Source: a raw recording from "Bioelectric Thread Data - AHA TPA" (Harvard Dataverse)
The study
Fibrin threads seeded with human iPSC-derived cardiomyocytes (WTC-GCaMP6f line) and 5% cardiac fibroblasts are meant to carry excitation between pieces of heart tissue. The collection records their electrical and calcium behaviour under different fabrication conditions.

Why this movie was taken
It is one of several repeated trials on one thread, unpaced or paced at 0.5-2 Hz, so trials are not independent. Culture in RPMI/B27 is inferred from file names. Four panels show one field. Top: voltage-dye camera (di-4-ANEPPS), raw at left, -dF/F (0-2%) at right; motion and vibration dominate, so it is not a reliable voltage readout. Bottom: GCaMP6f, raw at left, dF/F (0-21.6%) at right, brighter for higher calcium. Channel identities are inferred. Stimuli: 8 pulses, first at 0.29 s, then every 1.000 s; site logged as "top right". A stimulus does not imply a response. 409 frames of 20 ms (averaged from 1 ms), 0-8.18 s, the whole recording; 60 µm per pixel before 2x enlargement (logged 12 mm field). Change is relative to a running baseline (2 s top, 4 s bottom), lightly smoothed and damped in dim areas. Motion is uncorrected; use of a contraction blocker is not recorded. Glow beside tissue may be scattered light.

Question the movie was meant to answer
Does calcium in the thread change during 1 Hz pacing, and if so where, when and with what relation to the stimuli?

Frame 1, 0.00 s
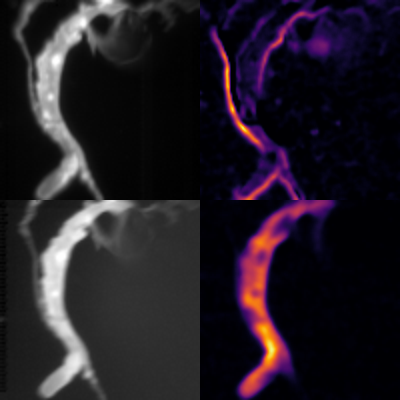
The thread is a strip of engineered heart muscle: iPSC-derived cardiomyocytes and a few fibroblasts in fibrin, forming a thick curved cable with a bent lower limb and thinner strands alongside. In coupled cardiomyocytes generally, an action potential passes from cell to cell through gap junctions. Calcium enters through L-type channels, with a contribution from the sarcoplasmic reticulum that is also present in iPSC-derived cells (PMC3069979), and drives contraction before being pumped away. GCaMP6f reports that calcium, pooled here over many cells per pixel. Pacing at 1 Hz will test whether each pulse evokes a transient and where it begins.

Calcium is already high along the whole thick thread, 0.29 s before the first logged pulse, so this activity cannot be a response to the logged train. Stimulation already running before the recording is the likeliest cause: sister recordings paced at 1.1 and 1.3 Hz also open in mid-cycle at their own pacing rate, whereas what looks like the same thread, left unpaced, beat only once in 8 s. One frame cannot show whether calcium is rising or falling, or where it started. The relative signal is strongest at the narrow lower bend, though uneven baseline fluorescence could contribute. The thin side strand shows almost no calcium change, perhaps because it holds few cardiomyocytes, though damping of dim areas could hide a signal. Bright edges in the dye channel suggest slight tissue movement and say nothing reliable about voltage.

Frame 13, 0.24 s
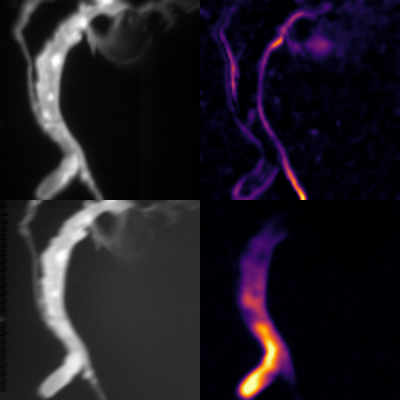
The thread is finishing one beat in sequence, with its upper part recovering while its lower limb is still being activated. Calcium falls from the upper arch downward, so that by 0.24 s the arch has almost returned to baseline, while in the bent limb it keeps climbing over roughly the first 0.15 s and then stays high. This settles what the first frame could not: calcium was already falling above and still rising below. The order fits excitation travelling through coupled cardiomyocytes from the upper thread toward the lower end. A spontaneous origin is less likely than an earlier, unlogged pulse, because the one spontaneous beat in an unpaced recording of this thread began in its middle and spread both ways. Regional differences in calcium removal could exaggerate the lag, and the wavefront's entry was not recorded, so speed cannot be measured.

The first logged pulse is still 0.05 s away, so this beat does not belong to the logged train. That pulse will reach a thread whose upper cells have largely cleared their calcium but whose lower cells may still be refractory. The shifting bright edges in the dye channel suggest movement, with vibration possibly contributing.

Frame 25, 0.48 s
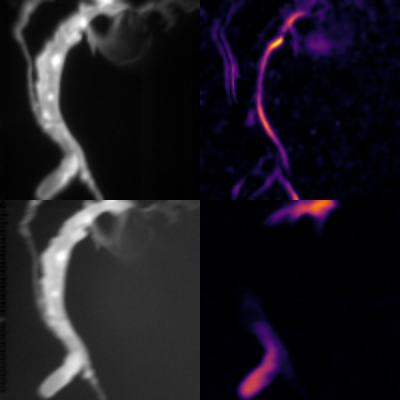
The thread begins a second calcium wave at its upper end while the lower limb is still clearing the first. No new rise is visible at 0.32 s, but by 0.36 s, within about 0.07 s of the first pulse, calcium starts climbing in the tissue at the top of the field, on the side of the logged electrode. It then strengthens and spreads toward the arch, and into the short branch beside the hole. This timing and place fit capture of excitable cells near the electrode and conduction from there, but a spontaneous beat could coincide once; later pulses will test that.

The visible edge advances roughly 1.2 mm in 0.12 s, or about 1 cm/s, taking 60 µm per original pixel; if the view instead spans the logged 12 mm, both figures double. The middle thread, now near baseline, has not yet responded, so the pulse did not activate the whole thread at once. Calcium in the lower limb only decays, presumably through SERCA and sodium-calcium exchange.

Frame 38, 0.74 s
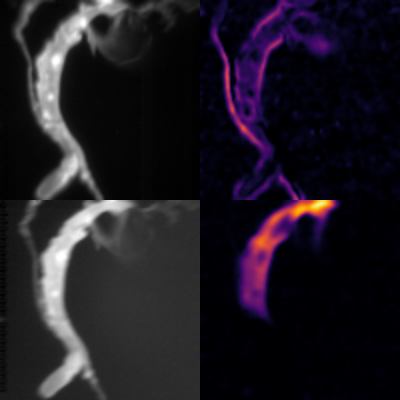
The upper thread's calcium wave is travelling down the cable, while the bent lower limb finishes most of its clearing from the previous beat. The leading edge passes through the arch and into the middle thread, reaching the approach to the narrowing by 0.74 s. It covers about 3 mm in 0.26 s at 60 µm per original pixel, still a little over 1 cm/s (or twice that on the 12 mm scale), with no obvious stall. This steady advance supports cell-to-cell conduction rather than simultaneous activation by the pulse. Behind the front, calcium keeps rising for about 0.3 s, so many cells are still loading as their neighbours downstream begin.

The limb falls to its running baseline by about 0.74 s, so its cells are probably excitable again before the wave arrives, although the raw GCaMP6f signal is still drifting down. Two weak spots within the active tissue match the brightest spots in raw GCaMP6f fluorescence; their high baseline may dilute the relative change, so they need not be conduction gaps. In the dye channel, the bright edges switch sides of the thread around 0.60-0.66 s, suggesting a minute sideways movement, perhaps as upper tissue contracts.

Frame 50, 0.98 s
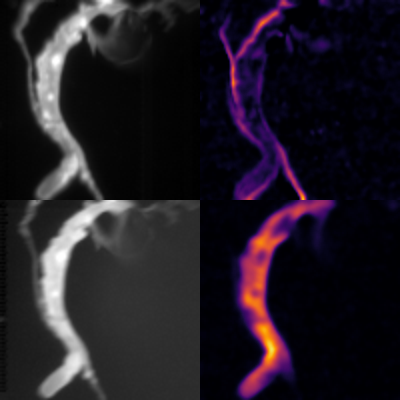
The wave from the first pulse now completes its run, so the cells of the whole thick thread are loaded with calcium together while the upper end has already begun to recover. The front enters the narrowing by about 0.82 s, rounds the bend and reaches the visible end of the limb by about 0.94 s, roughly 0.65 s after the pulse. It covers about 2.5 mm in 0.2 s, again near 1.2 cm/s (twice that on the 12 mm scale). The middle thread and narrowing conduct at most about a quarter slower than the rest, so the narrowing does not block conduction, and the limb was excitable again as expected.

Calcium signal keeps building at the bend to become the strongest relative change, as in the previous beat. The absolute fluorescence swing there is no larger than at the top, so its lower resting fluorescence probably accounts for much of this, rather than more calcium per cell. At the top it declines, presumably through SERCA and sodium-calcium exchange.

This pattern resembles that at 0.00 s, about one second earlier, as expected if pulses at 1 Hz were already running. One match to a pulse remains weak evidence by itself.

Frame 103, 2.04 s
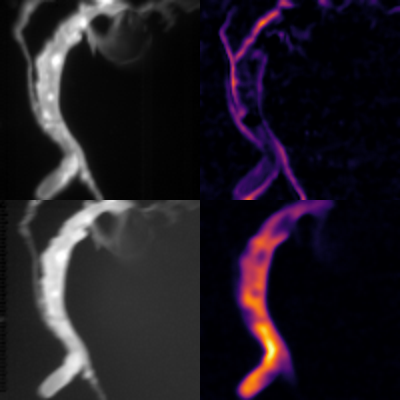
The thread repeats the same beat one second later, consistent with the second pulse (1.29 s) capturing tissue at its upper end. The upper thread is nearly clear at 1.34 s; by 1.52 s calcium is high there and the front has entered the arch, while the limb still clears the previous beat. The front then reaches the middle thread by 1.68 s and the bend by 1.86 s, at the same speed as before, and by 2.04 s the limb is loaded while the top recovers.

Delays after the pulse match the first wave, and the limb looks slightly fuller and the top emptier than at 0.98 s mainly because this frame falls 0.06 s later in the cycle. The limb is almost clear by 1.68 s, leaving only a short rest before reactivation.

A small patch on the faint strand at the far upper right, separate from the thread, fires on its own. Its calcium rises from about 0.90 s, peaks near 1.1 s and fades by about 1.7 s, and the second pulse evokes no new rise there. These cells are apparently neither coupled to the thread nor captured, a useful contrast with the thread's repeated, pulse-timed beat.

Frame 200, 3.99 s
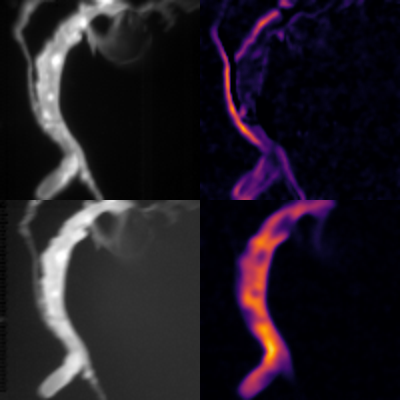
The thread holds a steady one-to-one rhythm, each beat probably captured near its upper end and conducted down the same path. At 3.01 s the third beat is loading the limb, at the phase expected from the 2.29 s pulse. After the fourth pulse (3.29 s), calcium first appears at the top by 3.37 s, nears the narrowing by 3.75 s, reaches the bend by 3.87 s and loads the limb by 3.99 s. These delays match the first wave within a few hundredths of a second, so no slowing, block or obvious beat-to-beat alternation is visible. An intrinsic rhythm only 5% off 1 Hz would have drifted about 0.15 s over three cycles, which makes capture more likely.

The thin side strand, silent until now, produces one transient of its own. Calcium rises at its kink from about 3.12 s, before the fourth pulse and while the neighbouring thread is already recovering, and fades by about 3.8 s. It follows neither a pulse nor the thread's wavefront, so a few cardiomyocytes there probably fire spontaneously without effective coupling to the thread.

The limb clears to its running baseline by about 3.75 s. Its dimmer end than at 2.04 s reflects a phase 0.05 s earlier, not a weaker beat.

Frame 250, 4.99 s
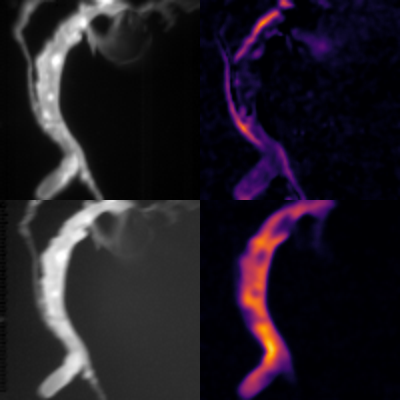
The thread completes another one-to-one beat and returns to almost the same calcium state one pacing period later. The fifth pulse (4.29 s) finds the top near its running baseline. No rise is visible there at 4.33 s, but by 4.49 s the upper tissue is strongly loaded, and the wave then passes through the arch and narrowing to fill the limb by 4.99 s. The front has nearly the same position as at 3.99 s, so this cycle lasted 1 s to within a few hundredths. Capture is the likeliest reason: in sister recordings the same thread follows pulses one-to-one at 1.1 and 1.3 Hz, which a fixed intrinsic rhythm could not do.

Each region holds visibly raised calcium for about 0.75 s, longer than the roughly 0.6 s the wave takes to cross the thread. At 4.49 s the new beat therefore starts above while the limb still clears the old one.

The dye-channel edges differ between these matching phases, especially along the side strand, so some of that movement is probably vibration not locked to the beat.

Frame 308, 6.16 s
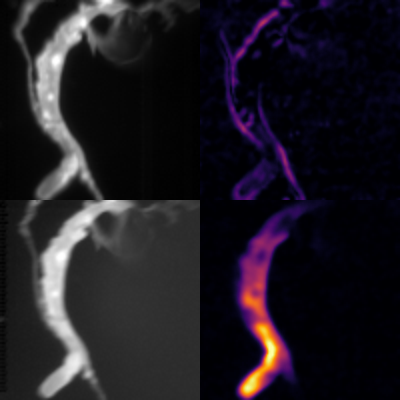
The thread carries its sixth one-to-one beat. The upper end, nearest the logged electrode, activates first while the lower cells are still removing calcium from the previous beat. About 0.08 s after the 5.29 s pulse, a small rise appears only at the top. By 5.57 s it has become a strong wave entering the arch, by 5.77 s it nears the narrowing, and by 5.95 s the front has entered the limb. By 6.16 s the limb is strongly loaded and the top is dim, much as at 5.19 s, so both ends still respond without obvious fatigue or alternation.

At the top calcium rises by 5.37 s and is still faintly raised at 6.16 s. The limb looks clear at 5.77 s but refills within 0.2 s, leaving little rest at 1 Hz. In the upper and middle thread the raw GCaMP6f signal is still falling when each new upstroke arrives, so calcium probably never settles fully between beats.

The separate patch at the far upper right fires again at about 5.55 s and fades by 6.2 s, some 4.6 s after its last transient and at a different delay after the preceding pulse. Its slow, unlocked firing contrasts with the thread's repeated local start after every pulse and favours capture of the thread.

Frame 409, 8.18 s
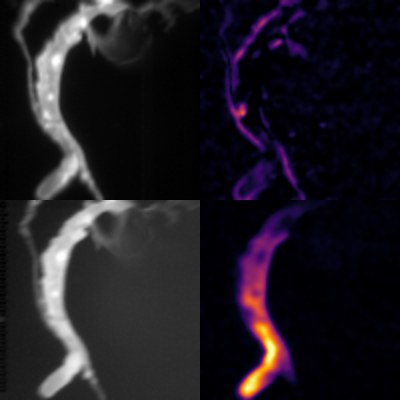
The thread completes its seventh and eighth beats one-to-one, and the last wave again starts at the top near the logged electrode and runs to the limb. No rise is visible at the top 0.03 s after the 7.29 s pulse, but the tissue there is loaded by 7.44 s. The front then enters the arch by 7.56 s, nears the narrowing by 7.82 s, rounds the bend by 7.94 s and fills the limb by 8.06 s. At 8.18 s the top has nearly cleared while the limb is still loaded, almost as at 6.16 s.

Eight pulses have each been followed by one wave, without progressive delay, block or obvious alternation. An intrinsic rhythm only 1% off would have drifted about 0.07 s over seven cycles, so capture near the top followed by cell-to-cell conduction is now the best explanation. The beat at 0.00 s fits the same train having begun before the recording, although the recording ends before the thread's own rhythm after pacing could be seen. The thin side strand showed no pulse-locked response of its own: its kink fired once, near 3.1 s, and stayed quiet through these last beats.

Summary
The thread works as a chain of coupled cardiomyocytes. Excitation probably passes from cell to cell through gap junctions, and in each excited cell cytosolic calcium rises, which GCaMP6f reports, then is cleared, presumably through SERCA and sodium-calcium exchange. At 0.00 s the cells were already in a beat, with the upper thread recovering while the bent limb was still loading. After the first pulse (0.29 s), calcium rose at the top by 0.36 s, passed the arch and middle thread by 0.74 s, entered the narrowing by 0.82 s and reached the limb's visible end by about 0.94 s. The wave travelled at roughly 1.2 cm/s at 60 µm per original pixel, or 2.3 cm/s if the view spans the logged 12 mm, slightly slower in the middle and narrowing but without a stall. Seven more waves followed the same path, one per pulse, about 1.00 s apart with no progressive change. Calcium stayed visibly raised for about 0.75 s locally. At 8.18 s the eighth beat was still under way in the limb. Two small patches outside the thread fired independently: one at the far upper right (about 0.9 and 5.55 s) and one at the side strand's kink (about 3.1 s).

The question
Yes, calcium changes during 1 Hz pacing, in one wave per pulse. It starts at the top, nearest the logged electrode, 0.07-0.08 s after the pulse where the sampling resolves it (0.36, 3.37, 5.37 s), and reaches the bend about 0.55 s after the pulse. The start is clear at 0.48 s, the loaded thread at 2.04 and 4.99 s, and the regularity in the kymograph. Within this movie the cause is only partly shown, because a beat preceded the logged train and pacing never changed or stopped. Sister recordings strengthen it: the thread follows 1.1 and 1.3 Hz one-to-one, yet unpaced it beat once in 8 s, starting in mid-thread rather than at the top. Capture near the top and conduction downward is therefore well supported. The dye channel gives no reliable voltage evidence.

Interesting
The beat before the train was already in step, as if a pulse had fallen near -0.71 s. The 1.1 and 1.3 Hz recordings also open in mid-cycle at their own rate, so pacing was very probably running before each recording. Confidence is high; stimulator records would settle it.

Conduction is slow, at about 1-2.3 cm/s, but continues through the narrowing. Stem-cell-derived cardiomyocytes on fibrin microthreads conducted at about 4 cm/s at day 7 and 24 cm/s at day 21 (PMC6004416), and adult human ventricle at about 46 cm/s (PMC5705709). Weak coupling, low sodium current or winding cell paths could explain it. I am fairly sure it is slow, but not why. Settling the pixel scale, motion-free voltage mapping, connexin-43 staining and sodium-channel block would help.

The thread rests only briefly: in its upper and middle parts GCaMP6f is still falling when the next upstroke arrives. In the sister recording at 1.3 Hz it still followed every pulse, but crossing the thread took about 0.66 s instead of 0.57 s, suggesting that incomplete recovery slows conduction. GCaMP6f kinetics and pooling of cells may lengthen the transient. Confidence is moderate; pacing at 1.5-2 Hz could reveal alternans or block.

The two patches fire spontaneously every few seconds, out of step with the pulses, in the sister recordings too. They are probably small groups of cardiomyocytes poorly coupled to the thread, and show that nearby tissue escaped capture. Higher-resolution calcium imaging with connexin-43 staining would test this.

